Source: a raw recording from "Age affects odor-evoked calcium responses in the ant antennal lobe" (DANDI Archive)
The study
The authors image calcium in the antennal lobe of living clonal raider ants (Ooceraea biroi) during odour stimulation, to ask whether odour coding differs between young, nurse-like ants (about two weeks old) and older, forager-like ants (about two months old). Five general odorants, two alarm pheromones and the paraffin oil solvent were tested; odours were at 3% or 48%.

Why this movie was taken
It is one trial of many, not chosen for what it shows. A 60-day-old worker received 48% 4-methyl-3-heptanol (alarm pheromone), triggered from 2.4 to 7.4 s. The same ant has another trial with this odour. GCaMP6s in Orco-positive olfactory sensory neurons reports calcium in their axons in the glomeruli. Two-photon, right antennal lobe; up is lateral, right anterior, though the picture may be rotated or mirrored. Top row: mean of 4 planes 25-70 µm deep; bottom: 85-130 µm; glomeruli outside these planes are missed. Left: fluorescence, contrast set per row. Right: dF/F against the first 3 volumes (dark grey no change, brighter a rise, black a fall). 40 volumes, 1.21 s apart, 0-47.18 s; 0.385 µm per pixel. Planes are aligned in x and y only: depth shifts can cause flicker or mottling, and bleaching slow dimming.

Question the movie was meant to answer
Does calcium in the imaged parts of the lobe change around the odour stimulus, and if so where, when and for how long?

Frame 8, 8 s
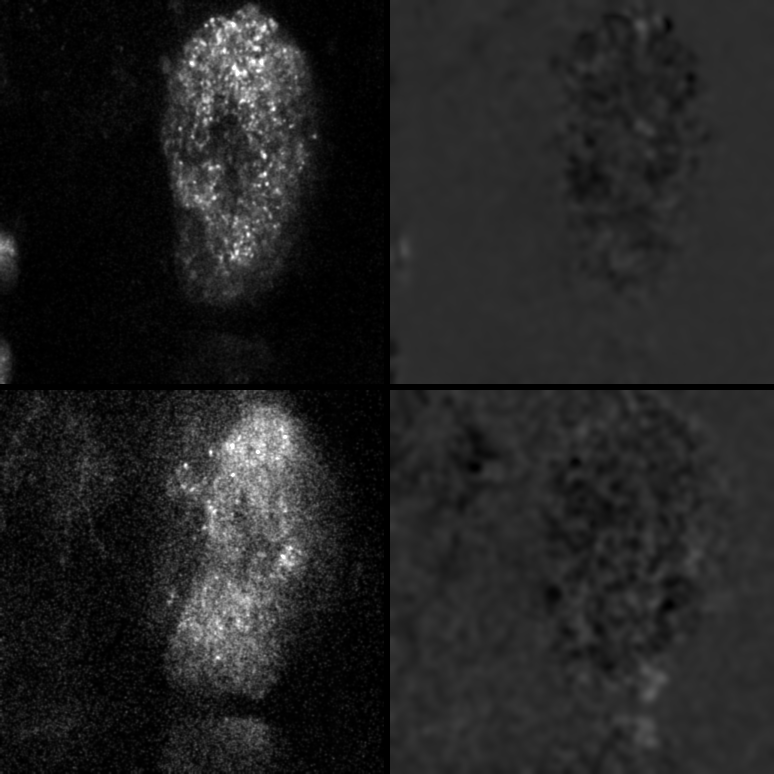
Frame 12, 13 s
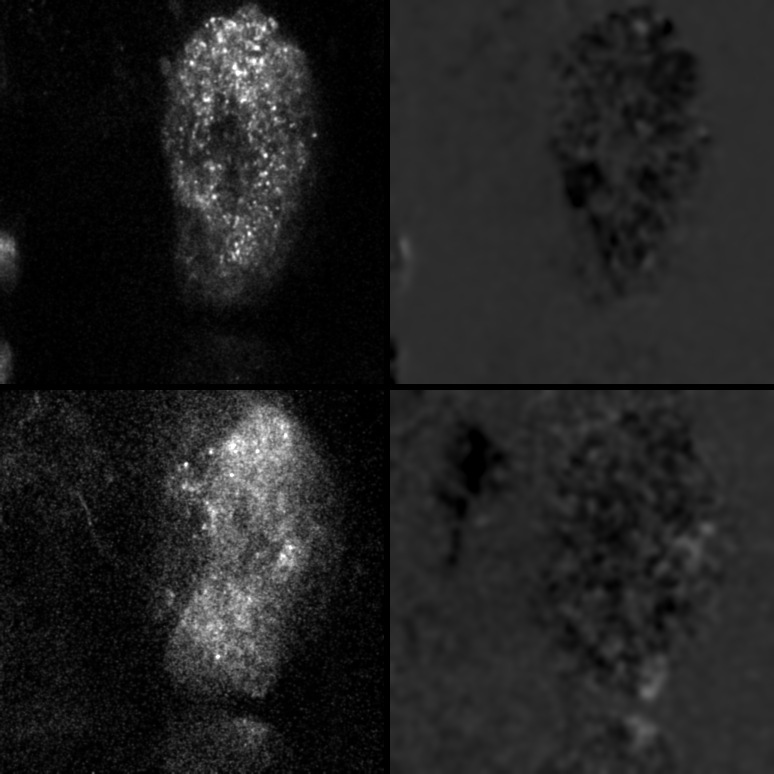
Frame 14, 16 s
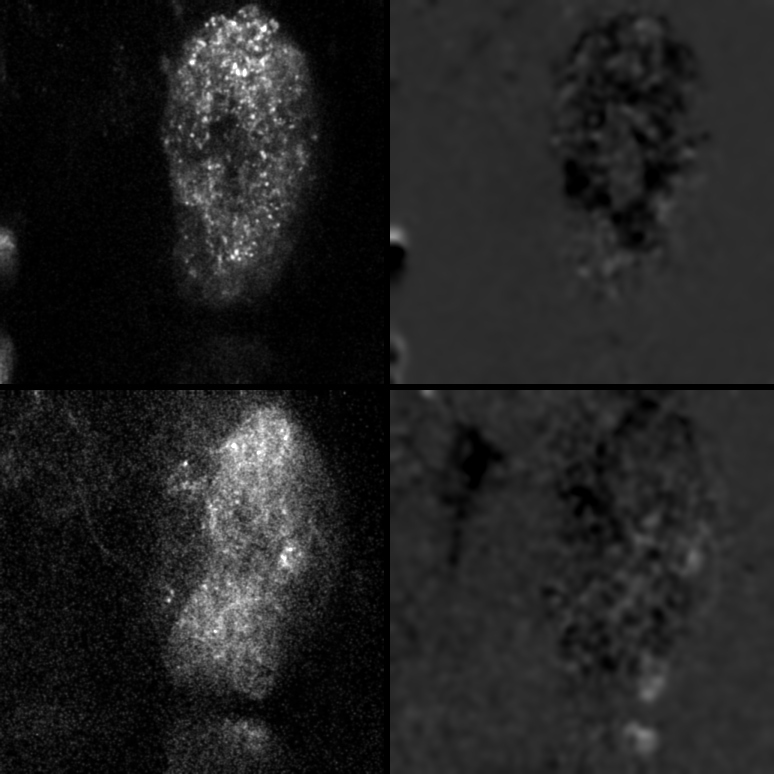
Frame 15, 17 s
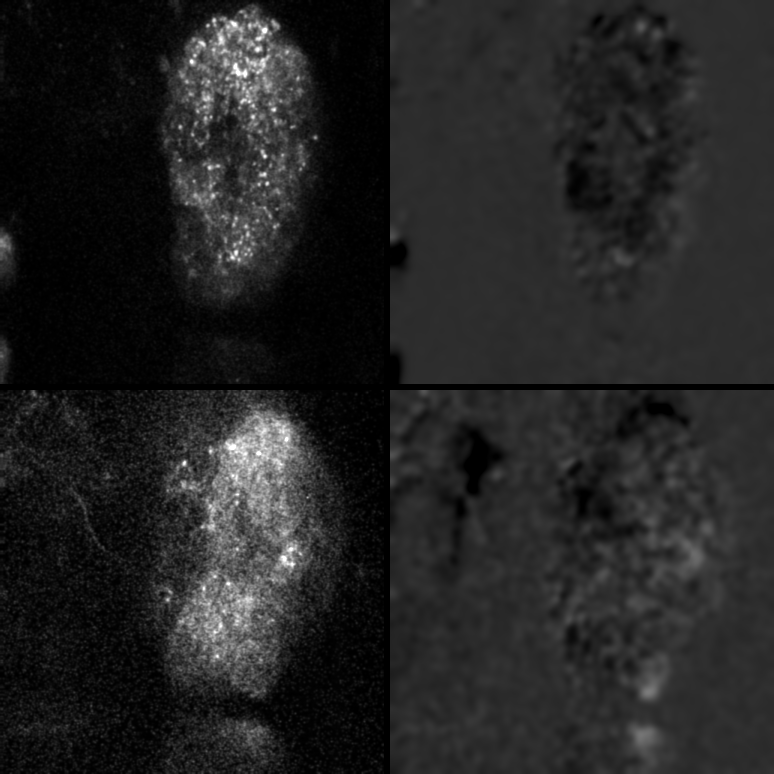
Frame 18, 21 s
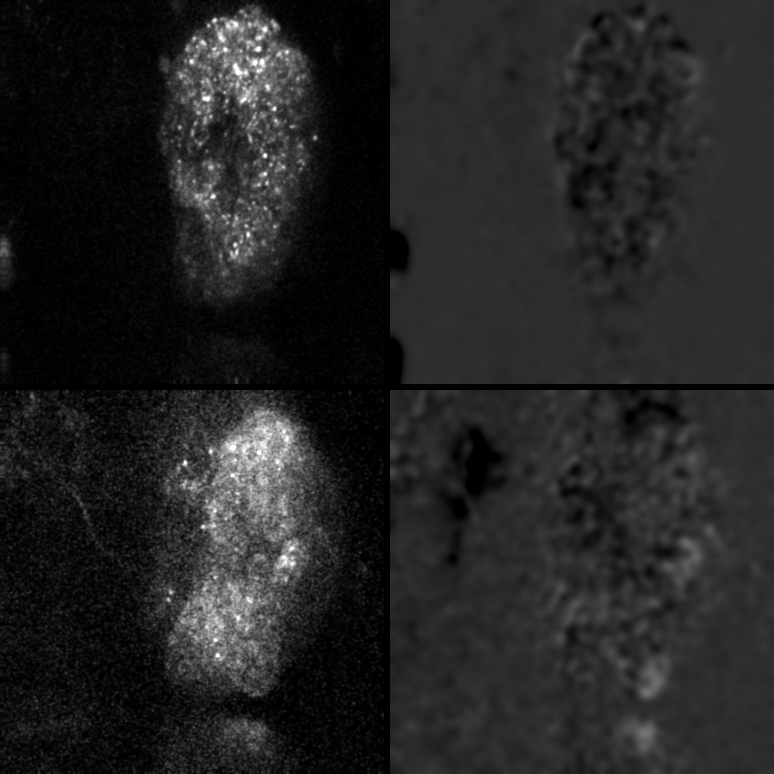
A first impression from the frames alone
Two facing patches across the gap rise and stay up together after the alarm pheromone. Seen: two glomerulus-sized patches brighten from about 7 s, while the lobe is nearly still. Both keep their places through 30 s, nearly vanish at 31 s and return weaker at 33-34 s. Earlier notes record the same pair in this ant's other trial with this odour and not in its ethanol trial. Established: sensory neurons sharing a receptor converge on one glomerulus, and 4-methyl-3-heptanol is expected to activate few. Inference: if the gap is the midline, these are mirror glomeruli of the two lobes, next to the midline, receiving matched input. An alternative is two glomeruli of one lobe separated by an unlabelled tract or fissure.

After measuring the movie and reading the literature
Alarm scent lights up two facing brain spots
In one older ant, two small spots facing each other across a dark gap glowed together for about 20 seconds in both alarm-scent trials checked but not in its one ethanol trial, possibly because each half of the brain has its own copy of the same scent-sensing spot.

What could not be tested comes first: there is no solvent trial, anatomical stack or one-antenna stimulation here, and everything below is one ant. The paired rise was seen in 2 of 2 trials with the alarm pheromone 4-methyl-3-heptanol and 0 of 1 with ethanol.

The recording shows calcium in olfactory sensory axons of a 60-day-old clonal raider ant. Two small patches brighten on opposite sides of a dark gap in the deeper planes. One lies in the anterior-medial corner of the lobe, the other about 19 um away; each is 7-8 um wide at half-maximum. They reach half-peak at 8.5 and 9.7 s and fall below half by 31.5 and 30.2 s. Their traces correlate at 0.93. Patches placed from this movie alone rise by 1.00 and 0.47 in the sister trial, and by -0.07 and -0.14 with ethanol. None of 242 discs elsewhere exceeds 0.19 in mean fractional rise in either heptanol trial.

Several measurements go against the first account. The lobe drifts in depth throughout. A motion model learned from ethanol predicts no rise at either patch, but it captures only 41% and 63% of the lobe's pattern changes in the heptanol trials; held-out discs leave errors of at most 0.24. The near-disappearance at 31 s comes with a lobe-wide dip and is partly a depth jump, although these patches fall more than the rest. A third site at the anterior edge rises as strongly in raw units in the sister trial, though weakly as a fraction, and is unresolved. Four planes are averaged in each panel, so patch shape and spacing are approximate; averaging alone cannot make a rise follow the odour. Scan fold-over is unlikely.

That the gap is the midline is inference. The lower edge is medial, the lobe above it is as long as whole lobes in other ants, and the facing edges run parallel. The second patch sits about 4 um beyond the exact mirror point, so different glomeruli in the two lobes, or two in one lobe across the hemi-lobe gap, remain possible. Three other ants show no such pair (0 of 3), but no tissue across the gap is in view there.

If it is the midline, matched responses are expected: both antennae face the odour tube, and the lobes of another ant are symmetrical. Responses outlasting an odour are known in fly receptor-neuron axons. The nearest paper, the source, reports sparse alarm-pheromone glomeruli in the right lobe. What is left as new is a paired response in one ant, probably left and right, caught by the position of the field.

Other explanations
Two different heptanol-responsive glomeruli, one in each lobe: about 0.2. For: the small mirror offset and unequal fractional changes. Against: near-mirror position and similar time course. 
Two glomeruli of one lobe, separated by the gap between dorsal and ventral hemi-lobes (a landmark in the Methods): about 0.15. For: such a gap exists. Against: the lobe above the gap is already full length, and this gap lies at its medial end. 
Depth motion producing both patches: about 0.05. For: drift exists; components fitted within the same trials account for 60-80% of A and B variance, as slow curves resemble each other; the ethanol model is incomplete. Against: no disc elsewhere comes near A or B in dF/F, and ethanol drifts without the pair. 
Solvent, air or valve effect: about 0.03. Against: absent with ethanol, presented through the same apparatus; no paraffin-oil trial seen. 
Fold-over or plane averaging: scan fold-over copying A into B below 0.02 (flipped fine texture correlates at most 0.16 over the search, the lower tissue with itself 0.94 between halves). Averaging four planes could merge sites from different depths and set apparent shape and spacing, but cannot by itself create a rise that follows one odour.

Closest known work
Nearest: PMC11265976, opened: same dataset, odour, indicator and sparse glomerular responses; it analyses the right lobe. Left as new: only the accidental second patch across the gap, in one ant. 
The earlier Cell paper behind its PGa/PGb names could not be opened (PMC10334690, an id tried from memory, is not in the open collection). 
PMC2841603 (Camponotus fellah), opened: left and right lobes have the same glomerular number and clusters, and some responses return to baseline over several seconds or have a prolonged tonic component; it images projection neurons, mostly in right lobes. 
PMC5960692 (Drosophila), opened: olfactory receptor neuron axons show prolonged responses that outlast a 10 s odour. 
PMC3824823 (honeybee), opened: glomeruli of the two hemilobes of one lobe receive largely similar sensory input, relevant to the single-lobe rival. 
PMC13733831 (ant spontaneous activity): only a short text was available and the search terms found nothing.

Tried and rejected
Rejected: depth drift as the main cause of the rises (with the stated limit of the model); scan fold-over. Not accepted as neural: the drop and partial return at 31 s, which goes with a lobe-wide dip. Left open: the anterior-edge rise near (300,156), which is large in raw units and small in dF/F; it sits in bright spots that drift could shift, but it was not settled. Not tested: matching A to G1-G4, PGa or PGb; which patch responds first (0-2 volumes apart at 1.21 s sampling).

